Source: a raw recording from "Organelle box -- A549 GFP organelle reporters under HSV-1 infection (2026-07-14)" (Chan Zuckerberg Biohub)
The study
Live human lung adenocarcinoma cells (A549), each well carrying one GFP-tagged organelle marker, were left uninfected or infected with mCherry-tagged herpes simplex virus 1 at MOI 3 and imaged by spinning-disk confocal every 3 h.

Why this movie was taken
It is one of 16 uninfected control fields (wells A1, B1) for this marker, for comparison with 32 infected fields (C1, D1). No virus was added here. Four panels show one field: top left, GFP-tagged NCLN (endoplasmic reticulum marker), a maximum projection that may not span the whole cell depth; top right, label-free phase, one plane; bottom left, the viral mCherry channel, one plane; bottom right, Hoechst (DNA), one plane. There are 7 frames, at 0, 3, 6, 9, 12, 15 and 18 h after virus was added to the infected wells; 0.351 µm per pixel. Fluorescence is shown with gamma 0.7 and fixed contrast; the brightest parts can saturate. Bleaching, drift and focus are uncorrected. Cells can move, divide or detach unseen between frames. The field was not chosen for what it shows and may be uneventful.

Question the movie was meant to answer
Without virus, do the ER marker, the cells and their nuclei change over 18 h, and if so how?

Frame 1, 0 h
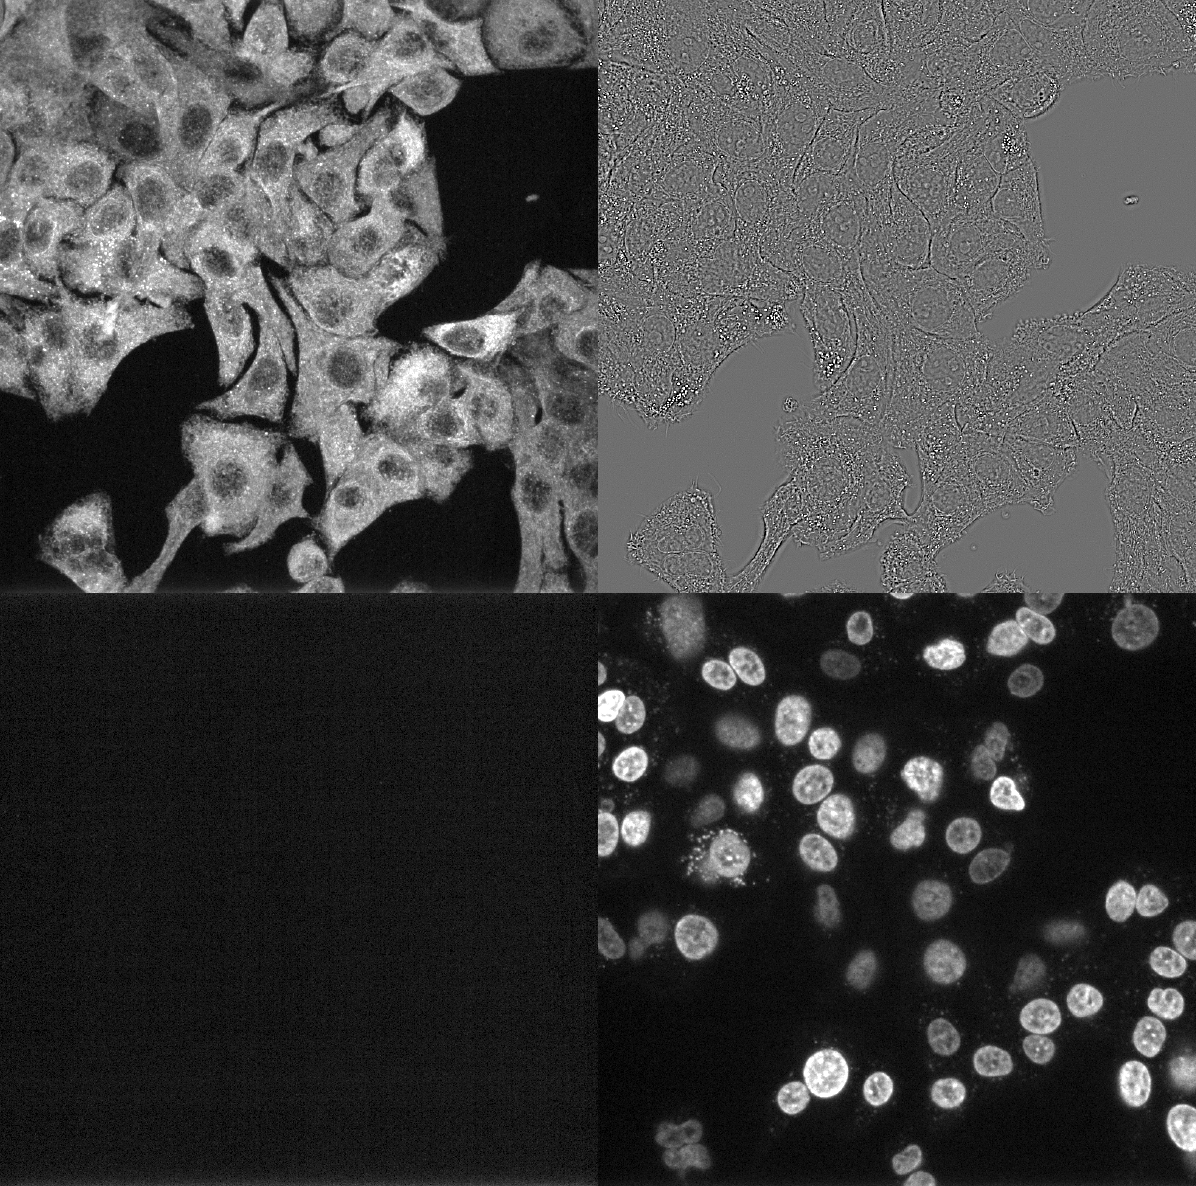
These A549 cells, epithelial-like lung carcinoma cells, are growing as an uninfected, still-subconfluent sheet, and their ER looks like that of healthy interphase cells. NCLN (nicalin) is an ER membrane protein; in other work it forms a complex with NOMO and TMEM147 that joins ribosome-bound translocons to help insert multipass membrane proteins. Its GFP tag therefore reports the membrane network where cells make membrane and secretory proteins and which is continuous with the nuclear envelope. Here NCLN fills the cytoplasm out to thin edges and is dim over the nuclei, with fine tubules unresolved. It is brighter in some compact cells, probably from thicker cytoplasm or uneven expression. Scattered bright puncta could be ER-derived structures or autofluorescent lysosomes.

Cells are tightly packed on one side, while others spread or extend long processes into bare substrate, so there is room to migrate and proliferate. Most nuclei are smooth ovals with textured chromatin and no clear mitotic figures; a few are lobed or clustered, and one cell has Hoechst-positive perinuclear specks, possibly dye in lysosomes. The viral mCherry channel is blank, as expected.

HSV-1 commonly remodels nuclei, membranes and cell shape, so this field tests how much ER, nuclei and cell arrangement change over 18 h without it.

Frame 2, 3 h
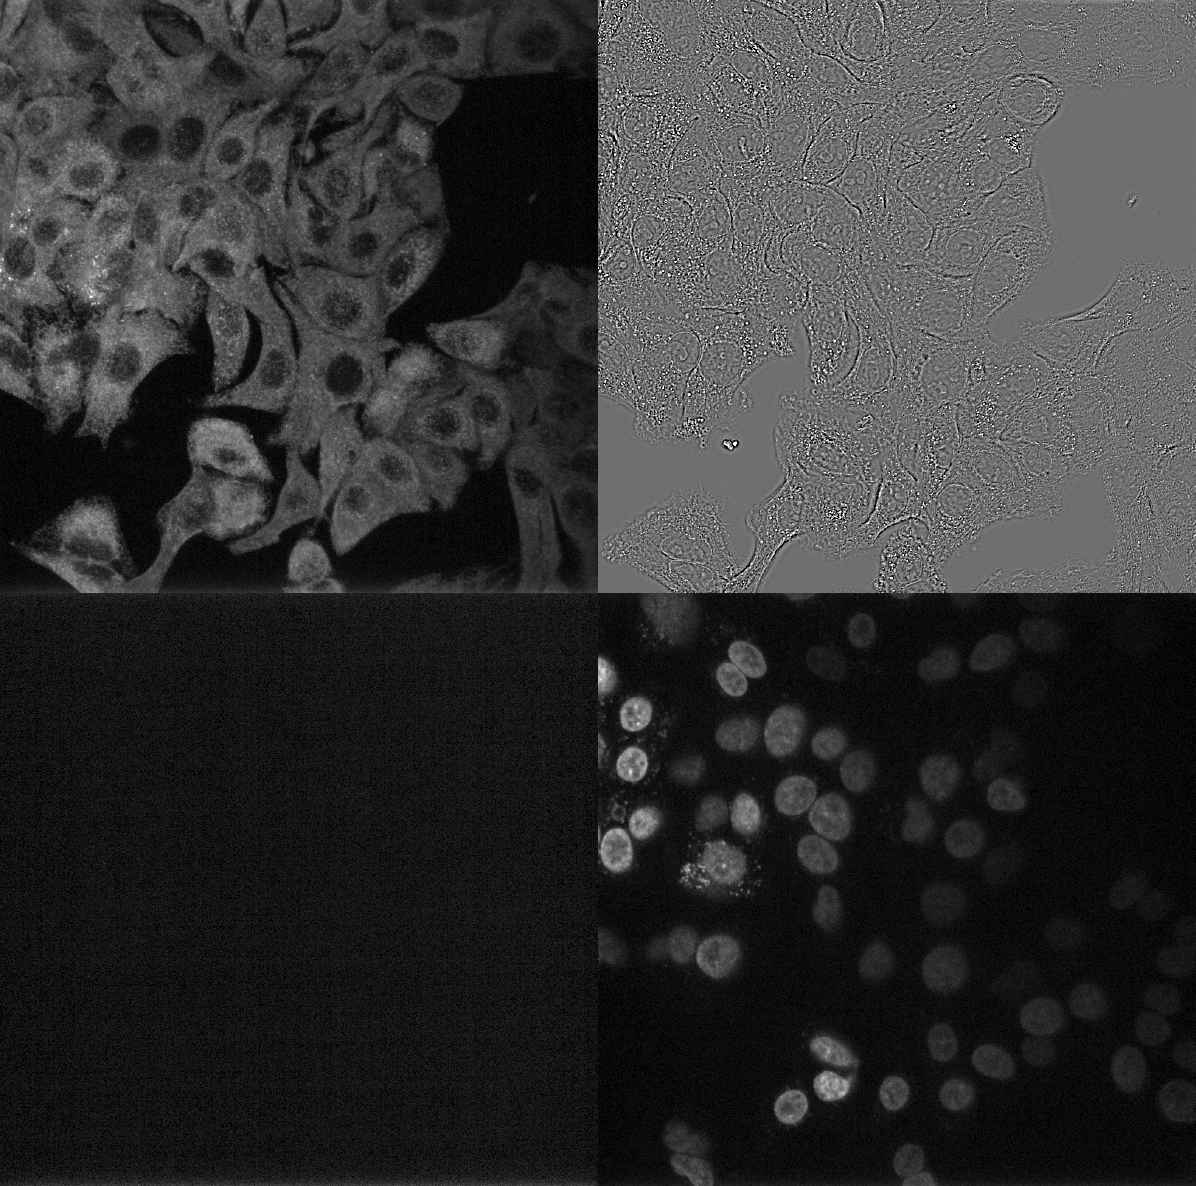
The uninfected cells keep cycling and moving. In the lower part of the sheet, one broad cell has almost certainly divided: where it had a single, very large nucleus at 0 h, two smaller, bright nuclei now lie side by side in two compact cells. The large nucleus fits a cell late in the cycle with replicated DNA. Mitosis itself fell between frames. Both daughters hold plenty of NCLN, as expected when the ER is partitioned as a continuous network. They are brighter than their neighbours, probably because they are still thick and incompletely spread.

Cells beside the bare gaps push out ragged, ER-filled protrusions, while the packed interior rearranges only modestly. The cell with perinuclear Hoechst specks persists.

NCLN and Hoechst both dim, most strongly on the same side of the field, so uneven illumination, focus or bleaching is likelier than ER loss; softer chromatin texture there is equally unreliable. The ER still fills the cytoplasm around dark nuclei, and viral mCherry remains absent.

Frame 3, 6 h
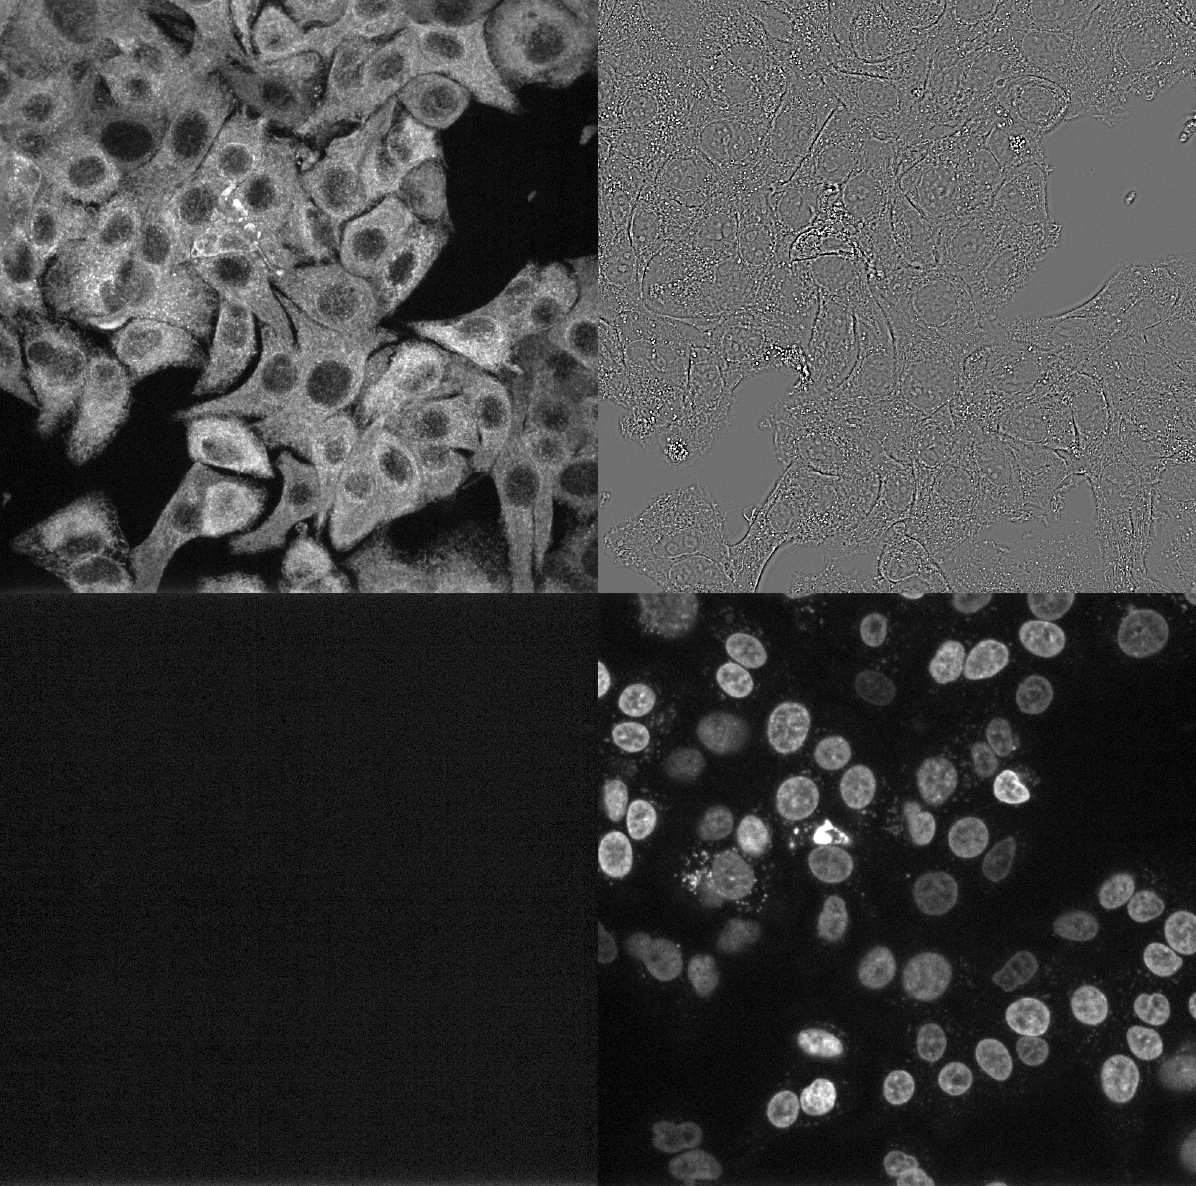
The main biological event is that one cell deep in the packed sheet has died, showing that isolated deaths occur without virus. Its large oval nucleus at 3 h is replaced by a small, angular, intensely Hoechst-bright mass, while the cell has collapsed into a refractile remnant with bright NCLN strands. Condensed chromatin and shrinkage suggest apoptosis, though the steps fell between frames. Adjacent cells still surround the remnant, leaving no open hole. An angular, bright nucleus at the free edge is not a second death in progress: it already had this size, shape and brightness at 0 h, and its cell remains intact.

Elsewhere, cells keep remodelling: a broad ER-filled cell margin extends into the bottom gap and roughly halves it, while ragged fronts on the opposite edge become smoother. The two daughters' nuclei have moved apart, but both cells remain compact and NCLN-rich.

NCLN and Hoechst recover across the previously dim side, supporting the view that the 3 h fall was optical rather than ER loss. Surviving cells keep an extended ER around mostly oval, textured nuclei.

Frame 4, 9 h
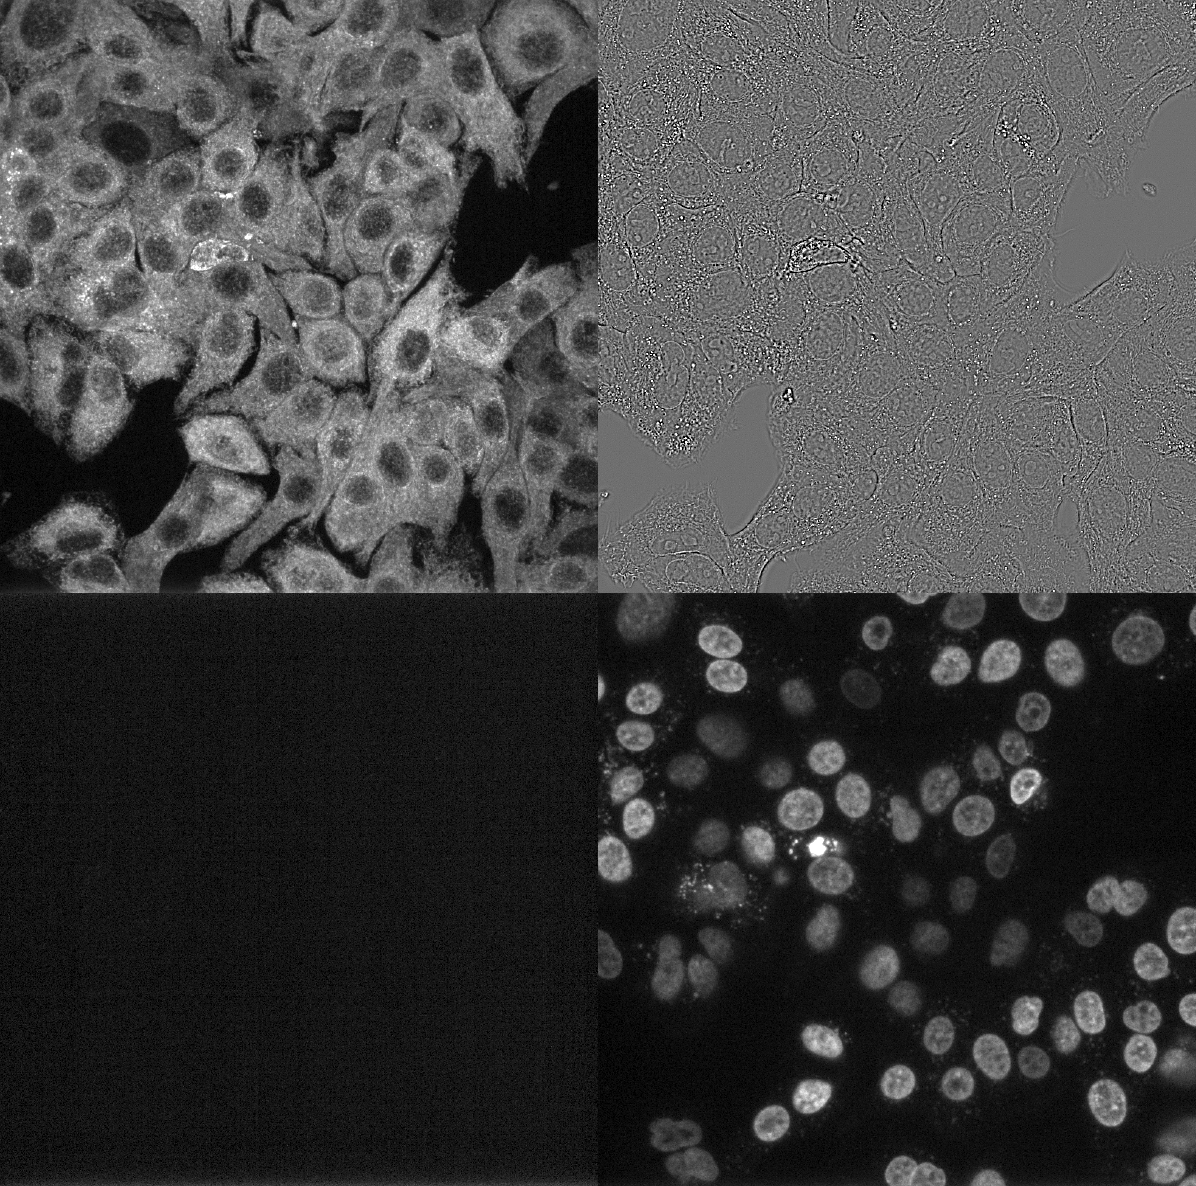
The sheet is proliferating faster than it is losing cells. Four large nuclei at 6 h, two in the centre, one in the upper interior and one toward the lower right, have probably each given way to two smaller ones: the parent nuclei measure about 180–220 µm² in the imaged plane, and most daughters 80–100 µm². The central daughters lie in compact, rounded cells with NCLN around each nucleus, so ER was inherited and surrounds interphase nuclei again. Mitoses fell between frames, making parentage inferred; the dim Hoechst of the central and upper pairs probably reflects halved DNA content and nuclei lying off the imaged plane.

Cells also invade free space: one NCLN-rich cell reaches into the corner of the right-hand gap, a long protrusion descends along its upper edge, the lower-left gap narrows and the bottom gap shrinks to narrow clefts. Of the earlier daughters, one has spread and dimmed, supporting the thickness explanation.

The dead cell's chromatin is more compact and its NCLN strands have shortened and fragmented, while neighbours press in, perhaps clearing it. The bright edge nucleus remains in an intact, ER-filled cell. Elsewhere ER organisation is steady, and viral mCherry is absent.

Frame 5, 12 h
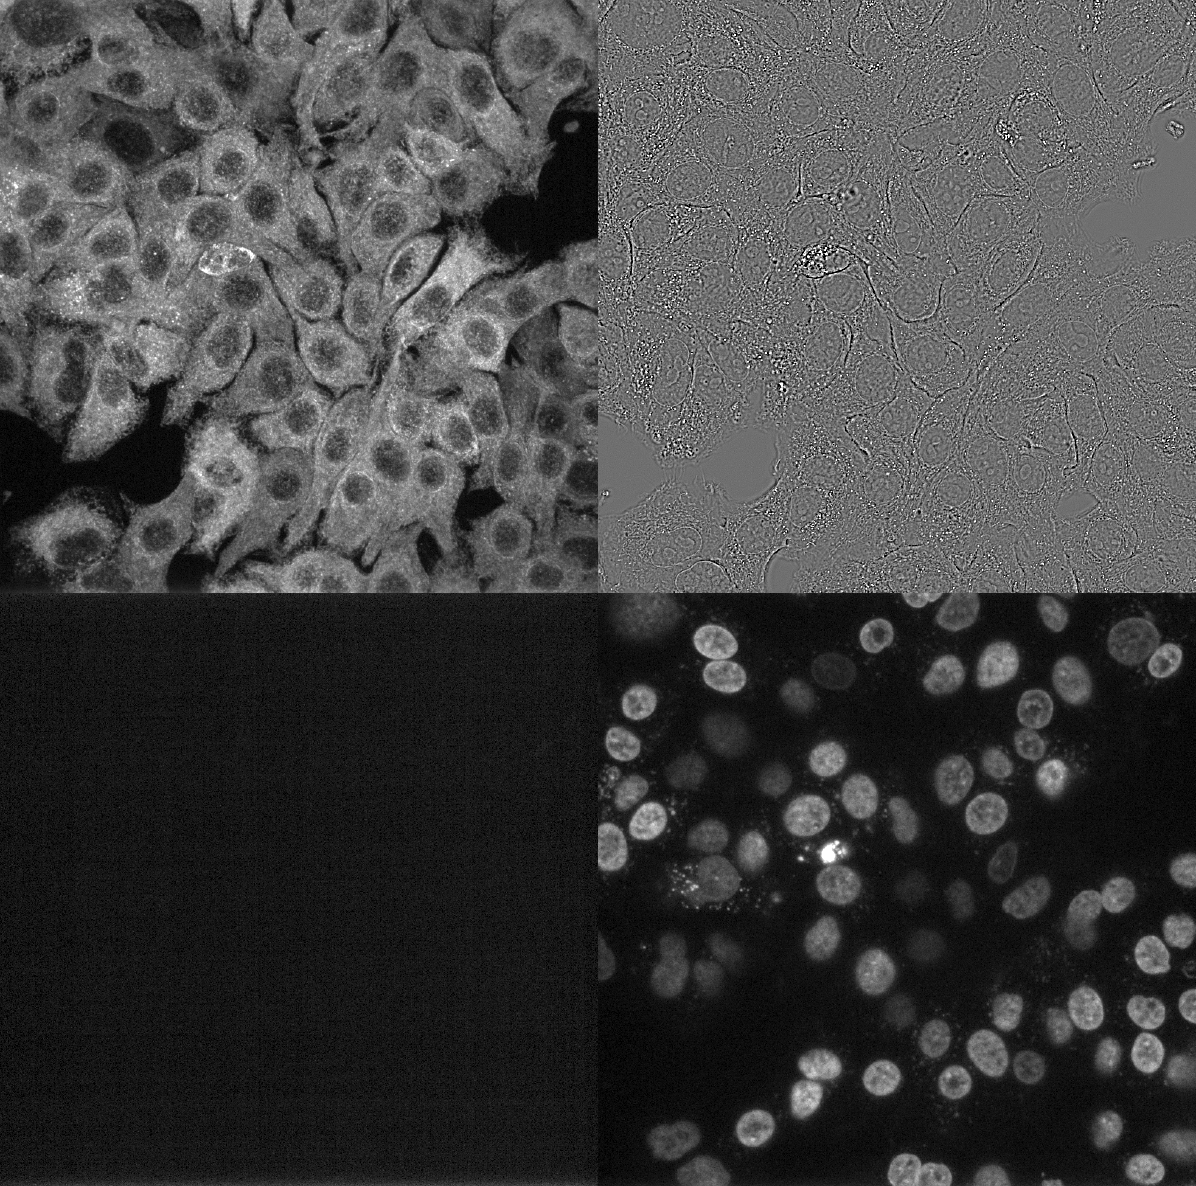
The uninfected sheet is still growing and spreading over bare substrate. NCLN-rich cells converge on the right-hand gap from both sides, nearly halving it: the upper cells advance, and the bright cell below shifts its nucleus and ragged, ER-filled front into the corner. The ER travels with the advancing cytoplasm.

Near the lower right, one large nucleus has probably given way to two smaller ones, each in an ER-filled cell, though mitosis again went unseen. The small bare patches beside them are what remains of the nearly closed bottom gap. By the lower-left gap, the NCLN-bright daughter loses its smooth outline, extends ragged margins and meets its sister: their nuclei, about 20 µm apart at 9 h, now touch, and no border is resolved between the cells. Overlap is the likeliest reading.

The bright edge nucleus has lost its pointed corner and dimmed somewhat relative to its neighbours, though it is still brighter than them and no larger in the imaged plane. Its cell is intact and ER-filled, which argues against apoptosis; cell shape may set how compact this nucleus is. The true dead cell persists as an NCLN-rimmed oval, its condensed chromatin little changed since 9 h, so clearance is slow.

Elsewhere, ER and nuclei remain ordinary, with no viral mCherry.

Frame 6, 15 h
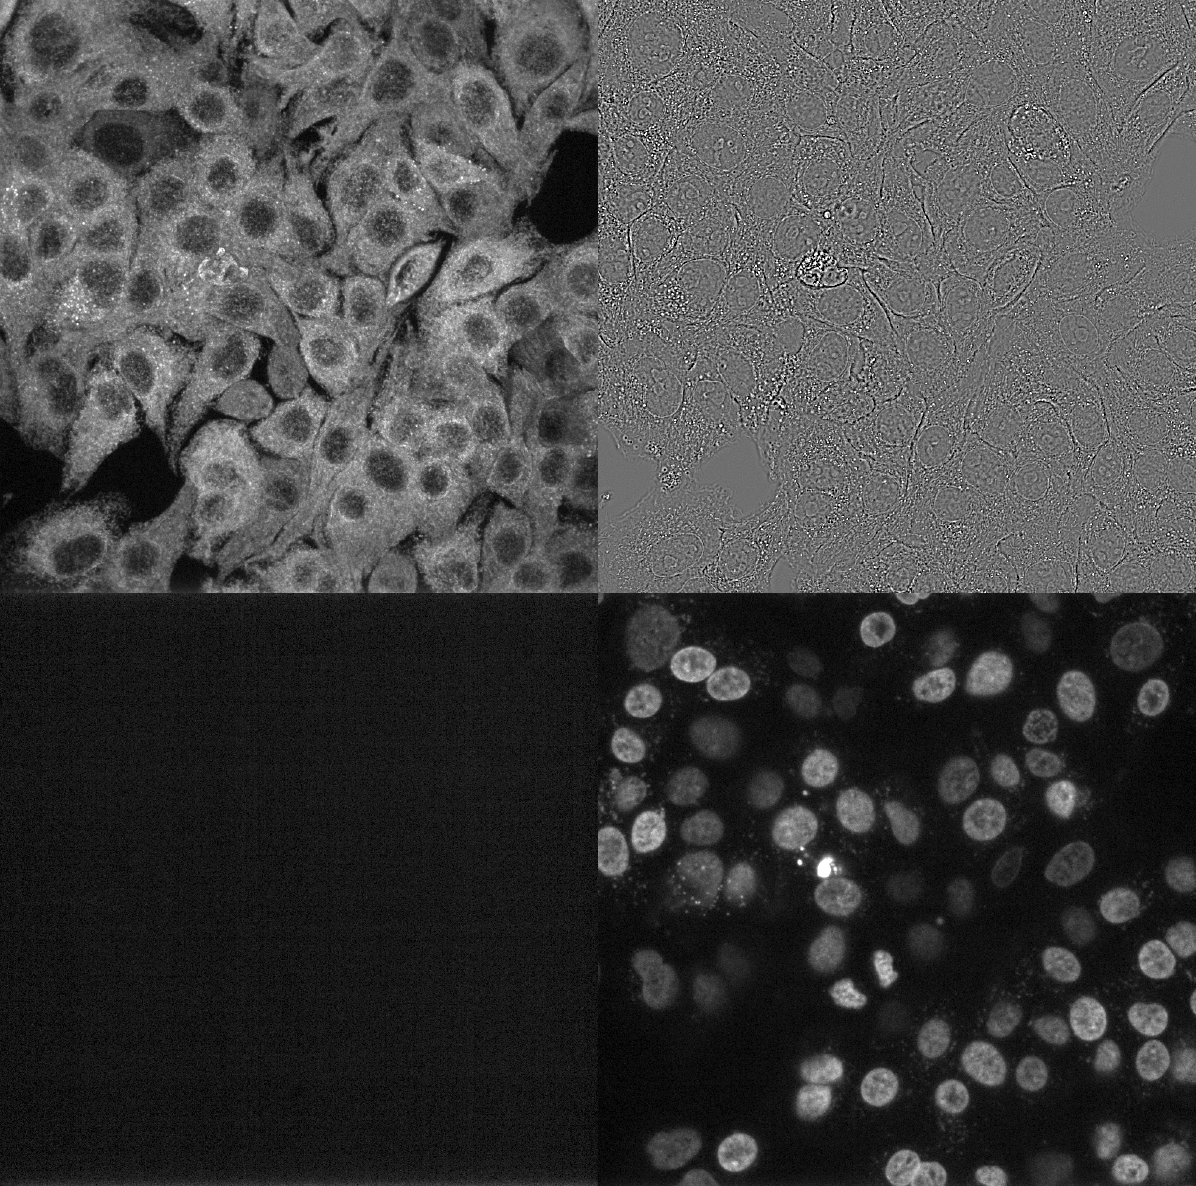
The sheet is still dividing, and this frame catches the end of a mitosis. Below the dead cell, one large oval nucleus has been replaced by two small, bright, indented chromatin masses, each in its own smooth, compact cell. Their matching size and paired, intact cells fit late telophase, with chromatin still decondensing, rather than apoptosis. NCLN fills both daughters almost evenly, without the usual dark nucleus, probably because ER lies above and below such small nuclei in the projection. Neither daughter is brighter than its neighbours, so recent division and thickness do not by themselves explain the NCLN-bright daughters seen earlier. A second division probably went unseen in the upper interior, where a faint, large nucleus has become two faint nuclei of about half its area.

Migration continues to close free space: cells fill the corner of the right-hand gap, a protrusion reaches across the lower-left gap and nearly splits it, and the last patches of the bottom gap have closed.

The dead cell's NCLN rim has broken into fragments, but its condensed DNA persists, consistent with slow clearance. Interphase ER is otherwise steady, and viral mCherry remains absent.

